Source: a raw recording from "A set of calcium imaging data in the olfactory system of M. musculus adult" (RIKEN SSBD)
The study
In vivo two-photon GCaMP imaging of sensory neurons, their axon terminals in olfactory bulb glomeruli, and mitral/tufted cells, comparing activity during nasal airflow (natural breathing, artificial sniffing or continuous flow) and during odors at several dilutions.

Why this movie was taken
It is one of many trials, not selected for what it shows, in a series pairing periodic with continuous airflow. The target is mitral/tufted cells, probably their dendrites in glomeruli (inferred); the GCaMP variant is not recorded. Labels suggest 'Hex' (hexanoic acid or hexanal) at 1:100 and one artificial sniff per 0.6 s. Both panels show the same 509 x 24 µm strip, about 0.66 µm per displayed pixel. Top: fluorescence in gray, lightly smoothed. Bottom: dF/F against the mean of 47-52 s, blurred by 4 µm: black no change, red +30%, yellow +80%, white +150% or more, blue -25%, cyan -50%. The 207 frames are 0.106 s apart, each the mean of 3 scans, covering 47.0-68.8 s of a 76 s recording. Odor and sniff times are not recorded; odor onset near 54 s is inferred from sampled trials of the series. Detector offset, motion and bleaching are uncorrected.

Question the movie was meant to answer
Does fluorescence change along the strip around the presumed odor period or with the sniff cycle, and if so where, when and in which direction?

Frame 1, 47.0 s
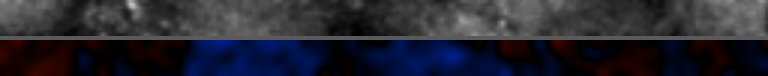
The strip probably crosses several glomeruli of the olfactory bulb, where axons of sensory neurons expressing the same odorant receptor release glutamate onto mitral and tufted cell dendrites. Those output cells spike, calcium enters, and GCaMP brightens. Periglomerular and short-axon cells also restrain them, so an odor can raise calcium in one glomerulus and lower it in another. Airflow itself can drive activity, because sensory neurons receive odor in pulses and some respond to mechanical force. The trial asks how the output cells combine a sniff-paced drive, presumably every 0.6 s, with 'Hex' arriving probably near 54 s.

For now the cells are at rest, before the presumed odor. Resting GCaMP shows broad, hazy patches of neuropil separated by dimmer gaps, with a few brighter spots that may be dendrites or small cell bodies. Two neighbouring patches, each roughly 90 to 100 µm wide and so about the size of a glomerulus, sit modestly below their own 47-52 s average, while tissue on either side is near or slightly above it. Calcium in those two patches may be in a trough, perhaps between sniffs or spontaneous bouts, and should rise above average within the baseline; one frame cannot separate that from slow drift or tissue motion.

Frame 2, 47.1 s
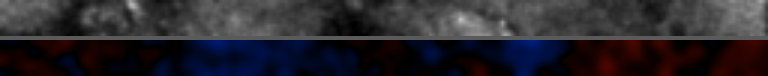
The output cells remain at rest, and nothing here looks like a coordinated response along the strip. One of the two low patches is still modestly below its baseline average, though less deeply. The other has mostly returned to average, while a wedge of tissue about 35 µm wide just beyond it, near average a moment ago, has dipped by roughly 10%. The two glomerulus-sized patches therefore need not share one trough; they may receive different input, or the same input with different delays.

The dip is several times larger than photon noise should leave in an area that size, and its outline is definite. It may be a separate group of dendrites losing calcium between bouts of input, since a drop of this size in 0.1 s is plausible for a fast GCaMP. Tissue moving out of the imaging plane could do the same, although the bright spots keep their places. A sniff-driven signal should recur in the same patch about every 0.6 s, which two frames cannot test.

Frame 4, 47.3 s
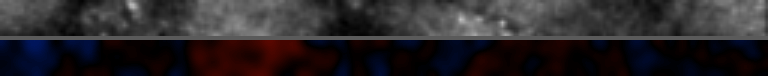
Dendrites in one glomerulus-sized patch, about 85 µm wide, have probably gained calcium together. The patch that was modestly below its baseline average is slightly above it one frame later and clearer still now, at about +6%. The rise follows the edge of its neuropil haze and builds over two steps, as expected if sensory axons or shared spontaneous input excited the mitral/tufted dendrites together. This supports the trough reading for this patch.

The neighbouring dip in the wedge beside the bright spots lasted a second frame, then returned to near average, so that group of dendrites seems to run on its own timing. Tissue at the end of the strip away from the bright spots slipped about 5% below average, too little to interpret alone. Changes of opposite sign argue against a uniform brightness shift, but focal movement could still mix them.

All this precedes the presumed odor, so airflow is a candidate drive; sniff pacing would require this patch to fall and rise again about 0.6 s later.

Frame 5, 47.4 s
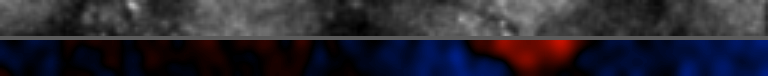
Calcium has probably risen in a second group of dendrites, just as the rise in the 85 µm patch begins to fade. In one 0.1 s step the wedge beside the bright spots, about 50 µm across at its widest, went from near average to about +15%, and over +20% along its edge. The tissue on both sides fell to about 7% below its baseline average. Firing in one glomerulus while its neighbours are inhibited, or are simply between their own inputs, could look like this, and falls of 7% in 0.1 s are plausible for a fast GCaMP.

The wedge is widest at one long edge of the strip and tapers across it, as expected if this narrow strip clips a rounded glomerulus that adjoins its neighbour along a slanted border. Brighter neuropil entering from another depth with a breath or heartbeat could also do this. However, the bright spots barely shift along the strip, so a simple slide along its length is unlikely.

The 85 µm patch has slipped from about +6 to +2%, as expected once its excitation passes.

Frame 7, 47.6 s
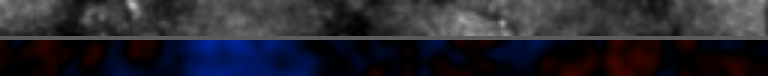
Dendrites in one glomerulus-sized patch have probably lost calcium as excitation waned. The hazy patch, about 85 µm wide and the one that rose by 47.3 s, went from slightly above its baseline average to roughly 10% below. The fall deepened over two steps and ended near the edges of its neuropil, as expected if one glomerulus's dendrites share an input. It returned to a low about 0.6 s after the first, matching the presumed sniff interval, but one cycle cannot separate airflow drive from spontaneous activity or rhythmic movement.

The wedge beside the bright spots kept its slanted edge as it faded, then fell to just below average in one step as its dim flanks recovered. An exchange across a stationary border fits neighbouring groups of dendrites excited at different moments. Tissue moving out of the focal plane and back could also produce it, so further cycles with the same order in the same places are needed.

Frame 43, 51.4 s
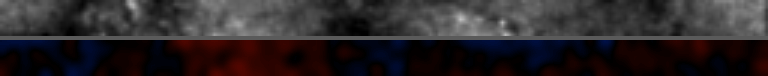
The dendrites of at least one glomerulus are following a steady airflow rhythm before the presumed odor. The hazy 85 µm patch rose together to about +13% at 50.9 s, fell below average by 51.2 s, and is climbing again now. Its troughs at 47.6 and 51.2 s are six 0.6 s intervals apart, as expected from sniff-paced drive. The present high is therefore a phase of the cycle, with no clear lasting change in calcium.

The wedge beside the bright spots pulses too, peaking about 0.1 s after the patch. The tissue on both sides of it, out to the far end, peaks roughly 0.3 s later still, nearly opposite the wedge. The order and the slanted border repeat cycle after cycle while the bright spots hold their places, which fits glomeruli with their own phases. In other trials of this strip with continuous airflow the rhythm is absent before odor, so it depends on pulsed airflow. Elsewhere, airflow excites sensory axons in about half of glomeruli (PMC13116878), and mitral and tufted cells lock to different sniff phases (PMC7378796). Small airflow-locked movement in depth remains possible.

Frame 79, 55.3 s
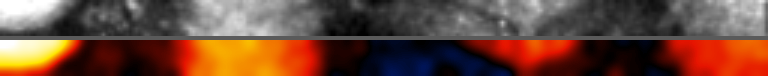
The presumed odor has now recruited mitral/tufted dendrites in several glomeruli, each with its own delay and strength. The 85 µm glomerulus led, rising to about +30% at 54.6 s and +70% at 54.7 s, when one at the far end also jumped to nearly +70%. A partly included glomerulus at the opposite end began about 0.1 s later, then exceeded +150% in places within 0.3 s and has stayed there. The far-end one fell to about +30% by 55.1 s and is turning up again, while the 85 µm one holds near +55%. Receptor affinity, odor arrival and local inhibition could all set such differences.

The wedge joined last, peaking near +50% at 55.1 s, after tissue beyond it had brightened at 54.7-54.8 s and faded. This supports separate units with different sniff phases. Sharp, stationary borders and large rises make movement an unlikely main cause. Tissue beside the wedge is slightly below average, but it dipped before odor too, so odor-evoked inhibition is unproven.

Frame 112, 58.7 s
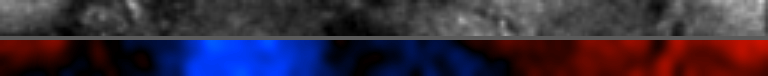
Odor-driven excitation has given way to suppression in one glomerulus, while two others fire with every sniff. The mitral/tufted dendrites of the 85 µm glomerulus have gone from about +55% to roughly 20-25% below their pre-odor average, crossing it near 56.2 s, and only a faint ripple of their rhythm remains. Adaptation of their sensory axons, lateral inhibition or depolarization block could do this; in other recordings, suppressed output cells nearly always had reduced glutamate input (PMC8059884). Bleaching should not spare the neighbours. In other trials of this strip with continuous airflow, this glomerulus instead kept pulsing during odor.

The partly included glomerulus has decayed from about +130% to +10%. The far-end glomerulus and the unit beyond the wedge pulsed together each 0.6 s, returning near or moderately above baseline between sniffs. The far-end peaks held near +70 to +80%, while its neighbour's grew from about +45 to +63% by 58.4 s. The dip of the far-end glomerulus by 55.1 s was therefore sniff phase, not early decay. Such sustained drive suggests odor is still arriving. The wedge, after its single large response, pulses more weakly than before odor.

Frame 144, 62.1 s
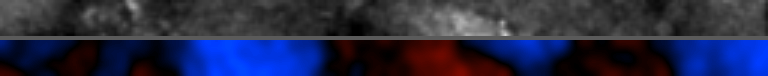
The odor-paced firing has stopped, and suppression has appeared in a second glomerulus. The far-end glomerulus and the unit beyond the wedge kept pulsing to about +60% with each sniff until 60.2 s, ten pulses in all; the next one, due near 60.8 s, never came. Odor drive therefore probably ended about then, some 6 s after it began. The unit beyond the wedge simply returned to near baseline. The far-end dendrites slid below their pre-odor average from 60.8 s and are now about 20% down without a clear pulse, while the 85 µm glomerulus sank to nearly 30% down and is at about -23%.

Suppression does not simply scale with peak excitation, since the most strongly excited, partly included glomerulus has settled only about 6% below average. Lingering inhibition, adapted sensory axons or post-firing hyperpolarization could each contribute.

The wedge and the tissue between it and the 85 µm glomerulus keep a weak airflow rhythm: the wedge is about 15% down now while that tissue is about 9% up, the reverse of 61.3 s. Opposite sniff phases fit, but such small exchanges could include tissue movement.

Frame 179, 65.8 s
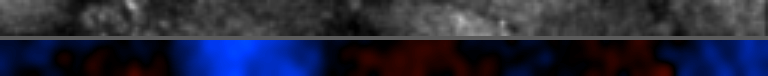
The far-end glomerulus is partly escaping suppression, and its airflow rhythm seems to be returning. Its mitral/tufted dendrites, held about 20% below their pre-odor average until about 63 s, now cycle from nearly 20% below at 65.5 s to about 5-10% below by 65.7 s. Fading inhibition or sensory axons recovering from adaptation could restore this drive; bleaching would not reverse. The 85 µm glomerulus has come back only from about 23 to 20% down and shows almost no pulse, so its suppression has lasted more than 9 s and probably depends on that glomerulus's own circuit or input.

The wedge and its neighbours still alternate within about 0.6 s: the wedge peaks near +15% at 65.4 s while both sides dip, then falls as they and the far-end glomerulus rise. Opposite sniff phases remain plausible, but airflow-locked movement could contribute to such small exchanges.

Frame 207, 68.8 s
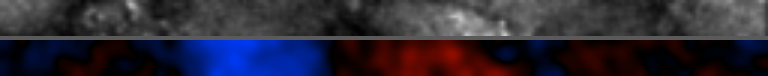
The far-end glomerulus has recovered most of its airflow-paced activity, while the 85 µm glomerulus stays suppressed. Mitral/tufted dendrites at the far end cycle from about 12% below their pre-odor average at 68.5 s to about average by 68.7 s, so their peaks now exceed the 5-10% deficit at 65.7 s. Its sensory axons or local inhibition have probably almost reset. The 85 µm glomerulus remains about 20% down with almost no pulse, some 12 s after it first fell below baseline. Because its neighbours recover under the same imaging, a local cause such as persistent inhibition or lost sensory drive fits better than bleaching.

The wedge peaks near +20% at 68.4 s, then dips as the tissue between it and the 85 µm glomerulus climbs to about +12% by 68.7-68.8 s. The bright spots stay in place through this exchange, favouring opposite sniff phases, although small out-of-plane movement remains possible. Airflow rhythm thus outlasts the presumed odor response, but returns unevenly across glomeruli.

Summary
Sensory axons excite mitral/tufted dendrites within each glomerulus, while local interneurons and adaptation can limit that drive; GCaMP reports the resulting calcium. From 47 to about 54 s, the 85 µm glomerulus rose and fell by roughly 10% every 0.6 s, as expected from airflow-paced input. The wedge beside the bright spots peaked about 0.1 s later, and the tissue on both sides of it, out to the far end, nearly opposite to the wedge.

At 54.6-54.7 s, presumably when odor arrived, the 85 µm and far-end glomeruli jumped to about +70%. The partly included glomerulus followed about 0.1 s later and exceeded +150% in places; the wedge peaked last, near 55.1 s. The 85 µm glomerulus crossed baseline near 56.2 s, was lowest (nearly 30% down) around 60.7-61.9 s, and remained about 20% down at 68.8 s. The far-end glomerulus and the unit beyond the wedge instead pulsed with every sniff, ten times, until 60.2 s, then stopped. The unit beyond the wedge returned to baseline; the far-end glomerulus sank to about 20% down and had nearly recovered by 68.7 s. Neighbouring glomeruli therefore diverged in timing, sign and recovery.

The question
Yes: fluorescence changed with both the presumed odor and a sniff-like cycle, though neither time was recorded. The 0.6 s rhythm before odor appears in the 85 µm glomerulus, the wedge, its flanks and the far end. It is absent before odor in two continuous-airflow trials of the same strip, so pulsed airflow drives it. Odor-period increases began at 54.6-55.0 s; in the far-end glomerulus and the unit beyond the wedge they lasted as sniff pulses for about 6 s. Decreases followed in the 85 µm glomerulus from about 56.2 s to the end, and in the far-end one from 60.8 s. The large, patch-bounded changes are clear. The small alternation around the wedge could still include airflow-locked movement in depth, and exact percentages depend on uncorrected detector offset.

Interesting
First, after a response of about 1.5 s the 85 µm glomerulus went below baseline and lost most of its rhythm for about 12 s. A second periodic trial repeats this, but in two continuous-airflow trials it kept pulsing to about +40% through the odor and sank only afterwards. Prior airflow pulses may have adapted or inhibited it, though the continuous trials have lower file numbers, so trial order could matter. Sensory adaptation, lateral inhibition or depolarization block could act. I am confident of the suppression, not the cause. Interleaved trials, and imaging its sensory axons with GABA receptors blocked, would help separate these.

Second, suppression did not scale with excitation: the partly included glomerulus responded most strongly but settled only about 5% below average, and the unit beyond the wedge pulsed to about +60% without lasting suppression. This suggests glomerulus-specific inhibition or input. I am moderately confident, as these units were only partly imaged. Whole-glomerulus imaging across concentrations would test it.

Third, the wedge and adjoining tissue alternated across a stable border, before odor and again at 68.4-68.8 s. They could be glomeruli with opposite sniff phases, giving the bulb a timing code. My confidence is moderate: the exchange needs pulsed airflow and bright spots elsewhere in the strip hold still, but movement in depth is untested. Recorded sniff times and a calcium-insensitive second fluorophore would distinguish firing from movement.

